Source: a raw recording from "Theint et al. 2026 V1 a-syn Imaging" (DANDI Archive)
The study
Lewy body dementias involve alpha-synuclein aggregates in cortical neurons and impaired visual perception. The authors inject primary visual cortex (V1) of Thy1-jRGECO1a mice with alpha-synuclein pre-formed fibrils, which seed aggregates, or a control solution, and image the awake mice through a cranial window over the following months.

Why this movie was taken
It is one of many sessions collected to measure spontaneous and visually evoked activity. Mouse 627, awake and head-fixed, 4 months after injection; which injection it got is not stated. Two-photon imaging of upper-layer V1; the red calcium indicator jRGECO1a brightens in neurons and their processes when they fire and does not report aggregates. Left: fluorescence. Right: rise above baseline (dF/F against each pixel's 30th percentile, black 0% to white +79%) in the same field; its faint flickering grain is photon noise. By protocol, gratings in one of 8 directions are shown to the opposite eye for 1 s, with 3 s of gray between; onsets and directions are not in the file. Excerpt of 59.6 s, 150 frames, 0.4 s apart, each averaging 4 raw frames; pixels 1.1 µm. Frames were rigidly aligned (shifts up to 12 raw pixels); motion in depth remains and bleaching is uncorrected.

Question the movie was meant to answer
Which neurons and processes in this field change their activity while gratings are shown, when, and how strongly?

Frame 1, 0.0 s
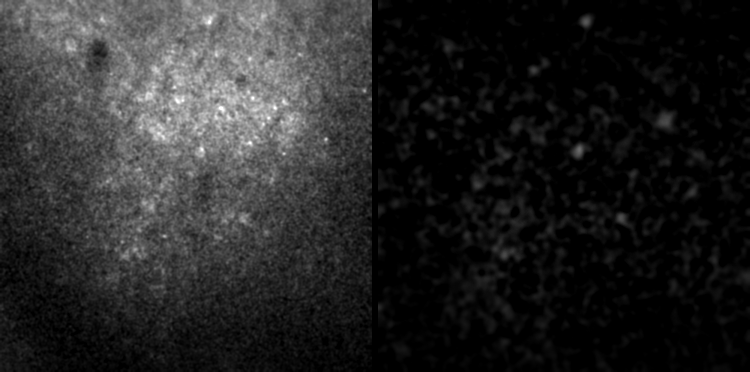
Upper-layer V1 is close to rest here, with only a few neurons or processes above baseline. In Thy1 lines the indicator is expressed mainly in excitatory pyramidal neurons, whose cell bodies sit in a dense felt of dendrites and axons. That neuropil probably supplies much of the diffuse fluorescence, while the dark round gaps are probably blood vessels, which carry no indicator.

When a pyramidal cell fires, calcium enters through voltage-gated channels and jRGECO1a brightens within tens of milliseconds. In V1 of Thy1-jRGECO1a lines half the signal is lost within about 0.1–0.2 s (PMC6181368), so a 0.4 s frame reports bursts rather than single spikes, and a signal lasting several frames implies continued firing. In healthy V1, a grating drives thalamic and local cortical input, and each neuron responds best to certain orientations or directions. Different gratings should therefore recruit different sparse subsets, on top of activity tied to arousal and movement. The study asks whether seeded alpha-synuclein aggregates alter this activity, although this mouse's injection is unknown.

At this moment a compact, roughly soma-sized spot near the middle of the field is moderately raised and coincides with a bright structure in the fluorescence; a few weaker ones are scattered around it. These are probably single active cells or local processes. The surrounding neuropil shows no coordinated rise, and one frame cannot tell evoked from spontaneous firing.

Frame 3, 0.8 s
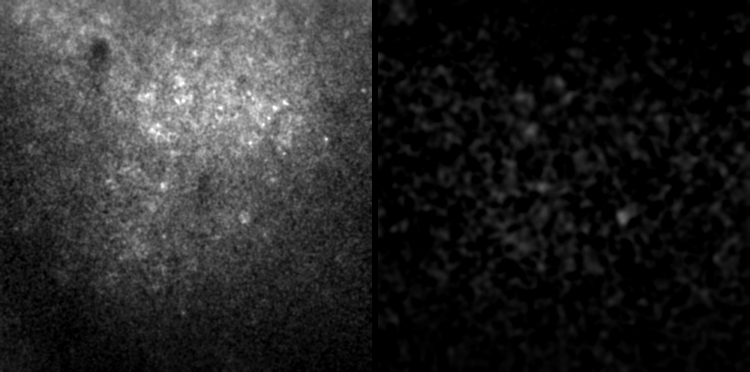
One neuron stays active while the rest of the field remains near rest. A roughly soma-sized body below and to one side of the earlier central spot was slightly raised at 0.0 s, brightest at 0.4 s (about 40% above baseline) and still raised at 0.8 s, when the fluorescence shows it as a small rounded profile. A rise and only partial fall over successive frames fits a short burst with some continued firing: calcium enters with the spikes, then is pumped out and buffered while jRGECO1a releases it.

The earlier central spot is gone by 0.4 s. With so fast an indicator a brief event can vanish between frames, and the resting cell outlines keep their shape and place, so a shift in depth is unlikely. A signal in one frame alone is still weak evidence for an active cell.

The neuropil is faintly higher at 0.4 s and falls back, too little to count as a shared response. One active cell without population recruitment looks more like spontaneous firing, though a weakly driving grating is not excluded.

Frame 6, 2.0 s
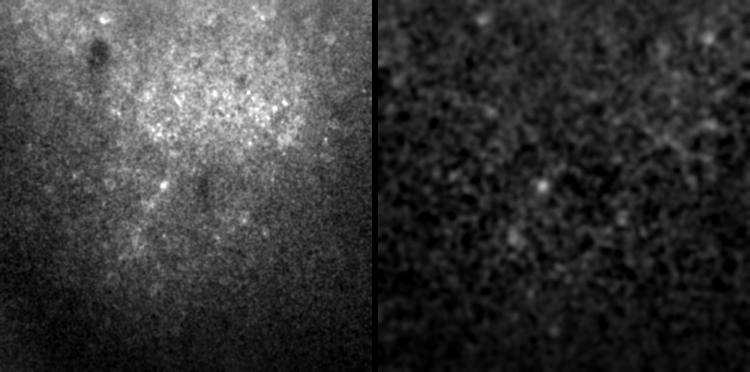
A neuron near the middle of the field goes through a strong calcium transient. It is slightly raised at 0.8 s, bright at 1.2 s and at the top of the dF/F scale at 1.6 s, so its true peak is unknown, and it has fallen to about 50% by 2.0 s. Calcium probably entered over more than one frame, as in a burst of spikes, before extrusion and indicator unbinding took over. The active profile is about 10 µm across, as wide as a small pyramidal soma, so it is probably a cell body; a faint oblique trail of fluorescence leading away from it at 2.0 s hints at a connected process.

The cell seen earlier fades slowly after 1.2 s, out of step with this one, so the two need not be driven together. Meanwhile the neuropil rises from about 3% to 9% above baseline between 1.2 and 2.0 s, most clearly in its upper half. The resting cell outlines stay in place and sharp, so this is not explained by a shift in depth. It could be population input, grating-driven or arousal-related.

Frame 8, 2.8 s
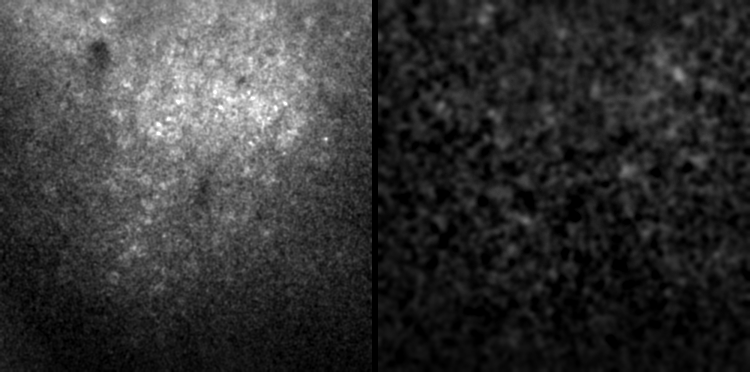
The local network reaches the height of its first shared rise while the neuron that fired near the middle of the field finishes recovering. That neuron's signal is much weaker at 2.4 s and lost in the background by 2.8 s, so the fall from the 1.6 s peak is spread over about 1.2 s. Indicator unbinding in these mice is faster than that (PMC6181368), so its firing probably tapered off rather than stopping at once. A graded decline with the surrounding cell outlines unchanged argues against a slip out of the focal plane.

The diffuse neuropil signal peaks at 2.4 s, about 10% above baseline across the field, and is lower but not gone at 2.8 s, when it falls most in the lower half and persists toward the upper right. The rise is brief, compatible with a grating response, an arousal fluctuation or movement. The dim corners, where there is little indicator, also brighten at 2.4 s, so part of the rise may be stray light rather than calcium. A few faint compact spots at 2.8 s are too weak, in a single frame, to count as newly active cells.

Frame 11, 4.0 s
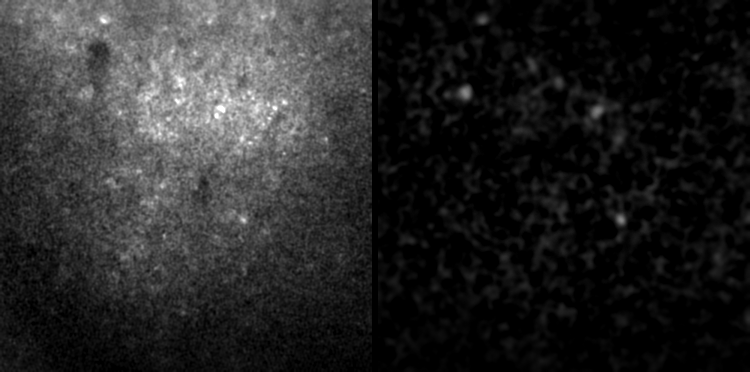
A few neurons fire one after another while the surrounding network quiets. A cell left of centre in the brightest band rises sharply at 3.2 s, is much weaker at 3.6 s and is lost by 4.0 s, as expected of a brief burst followed by calcium clearance. To its right, a roughly soma-sized profile, faintly ring-shaped in the fluorescence, is weakly raised at 3.2 and 3.6 s and moderately at 4.0 s. It is probably a pyramidal soma with a dim nucleus, firing longer or more weakly. Two more compact structures rise at 4.0 s. The one in the lower half of the field is the neuron that was active in the first second, now firing again after about 1 s of silence; the other lies below the large vessel and is seen in this frame only.

The neuropil keeps falling until 3.6 s and recovers only slightly by 4.0 s, so it was not yet at rest at 2.8 s. Staggered cells without a shared neuropil rise look more spontaneous than grating-driven, though sparse tuned responses remain possible.

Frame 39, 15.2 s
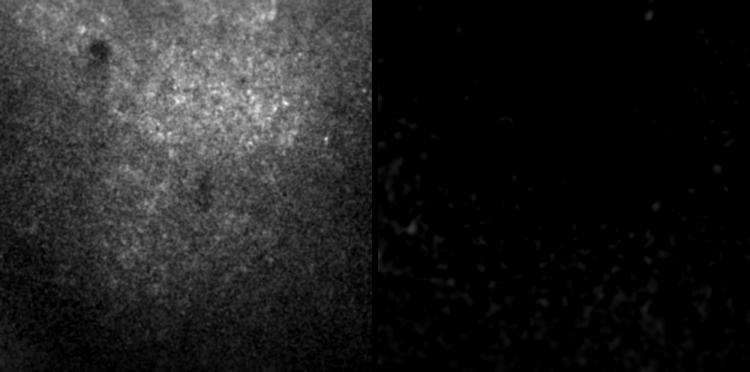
The network is co-activated again and again, at an interval that matches the trials, then drops to its quietest state yet. After the 2.4 s rise the neuropil peaks at 6.4 s (about 10%) and 10.4 s (about 7%), and a smaller rise of 4–6% lasts from 12.4 s to a last peak at 14.4 s. Peaks 4 s apart fit the grating cycle. Part of each, and most of the 14.4 s one, is equally strong in the dimmest tissue, so it may be light from the stimulus screen.

Single neurons follow other schedules. The soma left of the central dark gap that fired at 1.6 s bursts again at 8.4–8.8 and 10.0–10.4 s and nears the top of the scale at 12.4–12.8 s; it is lost by 14.4 s. A faint oblique line running from it at 14.8 s suggests its dendrite. A cell beyond the large vessel peaks at 12.0 s, and another in the brightest band at 12.8 s. Near the vessel one structure flashes at 13.6 s and a neighbour at 14.4–14.8 s.

At 15.2 s the whole field falls about 10% below its usual level. Resting cell outlines keep their sharpness, so a large shift in depth is unlikely; low input or a brightness change could explain it, and it need not mean inhibition.

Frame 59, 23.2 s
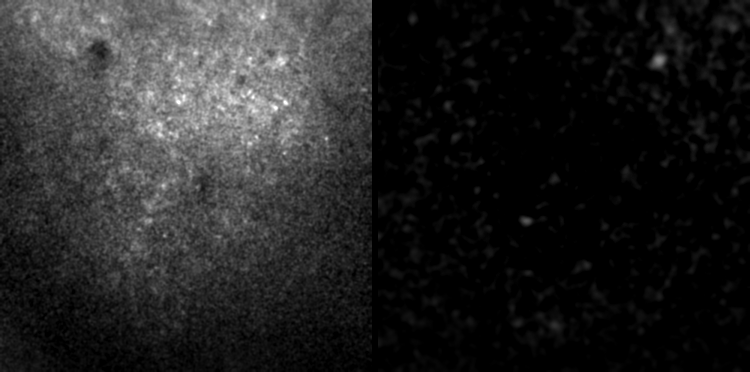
The network keeps a weak 4 s beat while a few cells and one brief shared activation come between the beats. A field-wide rise at 18.4 s follows 14.4 s by 4 s, and a small one comes at 22.4 s. Both are about as strong in dim tissue as in bright, so they report little neuropil calcium and may be mostly stray stimulus light. The neuropil is quiet at 19.2 s.

The cell beyond the large vessel, active earlier and again at 16.8 s, fires at 19.6 s, stays strong at 20.0 s and is faint by 20.8 s. A compact profile in the brightest band and one or two others are raised at 20.0–20.4 s.

At 21.2 s the neuropil rises about 6% across most of the field along with several compact, partly ring-shaped profiles, probably pyramidal somata. One cell at the edge of the brightest band is weak then, nears the top of the scale at 21.6 s and is almost gone by 22.4 s, as in a burst followed by calcium clearance. It peaks after the neuropil has mostly fallen, so common input probably recruited cells with unequal timing. Coming 2.8 s after the 18.4 s beat, the 21.2 s activation does not fit the trial cycle and is more likely spontaneous, arousal- or movement-related. By 23.2 s only isolated structures remain raised.

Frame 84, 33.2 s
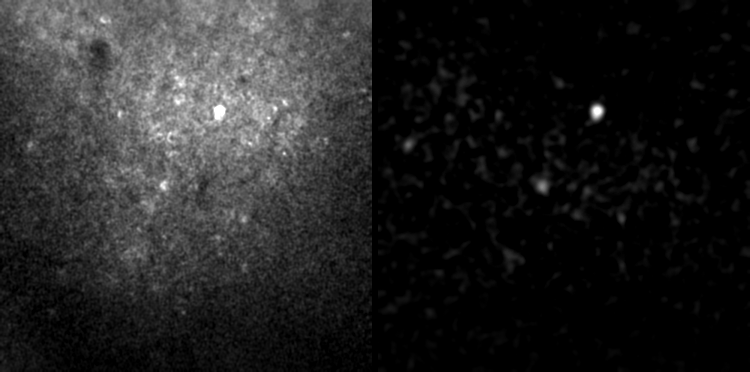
The network goes through its strongest shared activation so far, falls nearly silent, and is broadly activated again before individual neurons take over in sequence. The neuropil climbs from 24.8 s to about 16% above baseline at 26.4 s. Around it, the cell at the edge of the brightest band reaches the top of the scale at 25.2 and 27.2 s, one nearby fires at 25.2 s and another in the band at 27.2 s, so strong bursts fall before and after the shared peak.

At 29.2 and 29.6 s almost nothing is active; by 30.4 s the neuropil is raised about 13% almost field-wide, and it has mostly fallen by 31.2 s. Two compact structures in the lower field are strong at 30.4 s: one falls to half at 30.8 s, while the other, the neuron active in the first second, dips at 31.2 s and recovers at 31.6 s, suggesting repeated bursts. The two shared peaks are 4 s apart and continue the beat from 2.4 s, so gratings probably contribute.

A cell beside the large vessel then flashes at 32.0 s and is lost by 32.8 s. In the brightest band, the ring-shaped soma is weakly raised at 31.6–32.0 s, then reaches the top of the scale at 32.8 s and stays there at 33.2 s while its surroundings are quiet. Its sustained calcium signal implies continued or very strong firing, probably more than shared drive alone.

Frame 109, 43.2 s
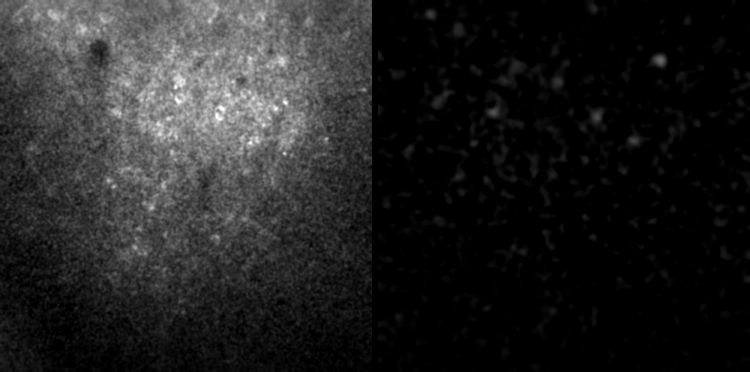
The network shows two kinds of shared activity: modest rises on the 4 s beat and one stronger local co-activation off it. The neuropil is raised at 34.4 s (about 8%), 38.4 s (6%) and 42.4 s (5%). Two small structures beyond the band, toward the upper right, rise above their surroundings at 34.4 and 42.4 s, one of them also at 38.4 s, so they are good candidates for visually driven processes or cells. The 42.4 s rise is nearly uniform and includes dim corners, so some of it may be stray stimulus light.

At 39.2–39.6 s almost nothing is raised; at 40.0 s neuropil in and around the brightest band brightens together with four compact, soma-sized profiles, probably neighbouring pyramidal cells sharing input. They decay unequally: two are weak by 40.4 s, two hold at the top of the scale and remain moderately raised at 40.8 s, and all are faint or lost at 41.2 s. The lower-field cell that fired at 30.4–31.6 s joins them, stays at the top of the scale through 40.4–40.8 s and is lost by 41.6 s, so its burst outlasts theirs. Falling 1.6 s after the 38.4 s beat, this event is probably internally generated or tied to arousal or movement.

By 43.2 s activity is sparse. The soma that fired strongly at 33.2 s is only weakly raised and shows a dim centre, probably its nucleus, supporting its identification as a neuronal soma.

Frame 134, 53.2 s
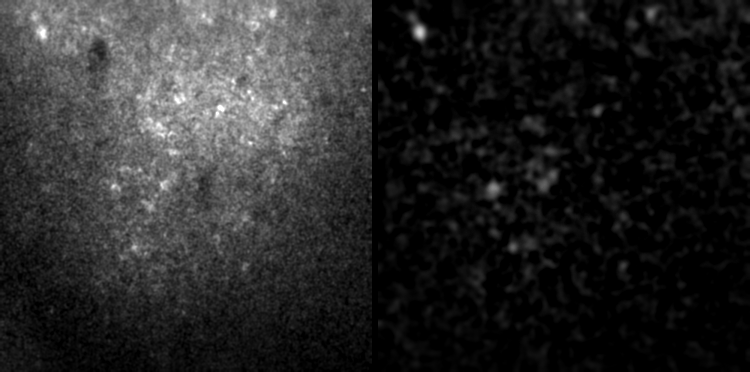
The network is co-activated four times with near silence between, and a few neurons then re-engage alone. The neuropil rises at 44.0 s (about 7%), 46.4 s (12%), 48.4 s (9%) and 50.4 s (13%); the 46.4 and 50.4 s peaks continue the 4 s beat and the other two do not. At the off-beat 48.4 s about eight compact structures are strong together, more than at either beat peak. At 49.2 s two compact cells in the brightest band and a pair of adjoining profiles below them are still active while the neuropil is quiet. As the 50.4 s rise subsides at 50.8 s, several compact profiles in and around the band remain strong, as expected of cells firing more than the shared input alone would require.

Nearly everything is lost by 51.2 s. Calcium signals in these mice halve within 0.1–0.2 s (PMC6181368), so cells can collapse within one frame, and the resting cell outlines stay sharp, so depth motion is not needed. The diffuse signal has often dipped about 0.8 s after a beat, which ties the fall to the trial cycle without showing inhibition.

The soma that fired at 33.2 s is active at 48.8–49.2 s and again at 52.4–52.8 s, a repeat but not proof of direction tuning. By 53.2 s it is weak, while a cell beyond the large vessel is strong and others beside the central dark gap rise.

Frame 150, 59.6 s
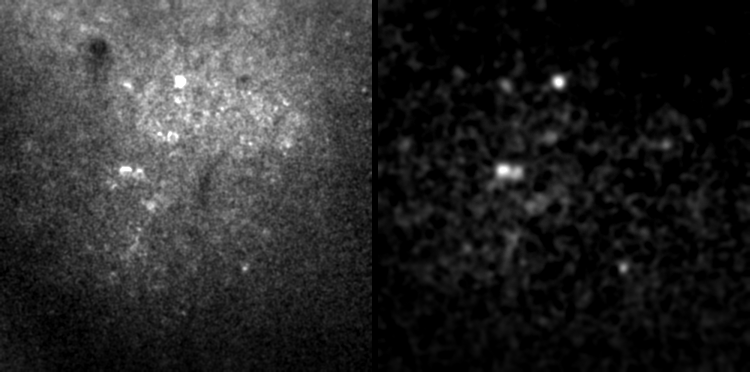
The network ends the excerpt with the largest shared activation of the minute, which outlasts itself in a few neurons. The beat at 54.4 s is modest and largely uniform across dim and bright tissue. Between beats cells fire with weaker neuropil rises: one in the brightest band is strong at 55.6 s, weaker at 56.0 s, raised again at 56.8–57.2 s and nearly lost at 57.6 s, as in repeated bursts. A ring-shaped profile in the lower field, probably a pyramidal soma with a dim nucleus, is active from 56.4 to 57.6 s.

At 58.4 s, 4 s after the last beat, the neuropil rises field-wide to more than 20% above baseline and about sixteen compact structures are strong together, including the band cell and an immediate neighbour. The fine structure of the whole field blurs at 58.0 s and recovers by 59.2 s, so the animal probably moved; the timing fits a grating, but movement and arousal probably added to the activation.

By 59.2 s the band cell has faded but its neighbour stays strong through 59.6 s. Left of the central dark gap, the stronger signal passes from one profile to the one beside it while both stay raised, so neighbours sharing input still fire on different schedules.

The neuropil collapses by 59.2 s, most completely beyond the band, when the cell outlines are sharp again.

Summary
Pyramidal neurons of upper-layer V1 share local and thalamic input, and jRGECO1a reports the calcium that enters when they spike. Over this minute the neuropil rose briefly every 4.0 s, at 2.4 s and each multiple of 4 s after it up to 58.4 s, the length of a trial. The largest of these rises came at 26.4, 30.4, 46.4, 50.4 and 58.4 s (about 12–23%). Part of each is a small brightness step of similar size in dim and bright tissue, lasting roughly as long as a grating; it appears in other sessions of the dataset too and is probably stray light from the stimulus screen. Allowing for it, the brightest neuropil still rose about 6% on the beat and dipped about 5% below its mean 0.8 s later. Other shared activations fell between beats, at 21.2, 40.0 and 48.4 s and near 8, 28, 44, 55.6 and 57.2 s. Strong bursts in single somata came at all phases: one reached the top of the scale at 32.8–33.2 s while its surroundings were quiet. Cell outlines stayed sharp in the near-silent states at 15.2 and 51.2 s, so these need not be depth motion, nor do they show inhibition. Clear motion blur occurred at 58.0–58.8 s.

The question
The movie answers this partly. The regular beat dates the gratings: they probably came on close to 2.0–2.4 s and every 4 s after. About 12 of 107 active structures followed a 4 s cycle beyond chance, against 0–3 for other cycle lengths; the steadiest lie beyond the brightest band toward the upper right and typically rose 15–20% above their surroundings. Most strong cells did not keep the beat, and several neared or exceeded the +79% display limit, so their true peaks are unknown. The rises at 14.4, 18.4, 22.4, 42.4 and 54.4 s are largely the uniform step, so those gratings evoked little neuropil response. Directions are unknown, so tuning is not testable, nor is any alpha-synuclein effect. The strongest event, 58.4 s, is on the beat but coincides with movement.

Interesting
1. Neuropil keeps the trial beat, whereas strong cell bursts are spread almost evenly over the cycle. In other mouse V1 recordings neuropil responses to gratings are also more reliable than those of neighbouring somata (PMC5519560). Fairly sure of the beat; the exact neuropil share is less sure because of the probable stray light. Record a blank with the laser off, and align trials to logged onsets, with running and pupil records.

2. Two close neighbours in the brightest band, about 20 µm apart, fired mostly apart: one strongly at 12.8, 55.6 and 56.8 s, the other at 27.2, 40.0 and 48.4 s, with both active at 58.4 s. Their preferred inputs may differ. Fairly sure of the timing, unsure of the cause. Measure direction tuning and noise correlations, with neuropil subtraction.

3. The second neighbour's transients were weak before 27 s and near or above the display limit several times from then on. Its resting brightness did not grow, so drift into focus is less likely than changing excitability, input or arousal. Low confidence in the cause. Track depth with a volumetric scan or inert marker, and check whether other cells grow similarly.

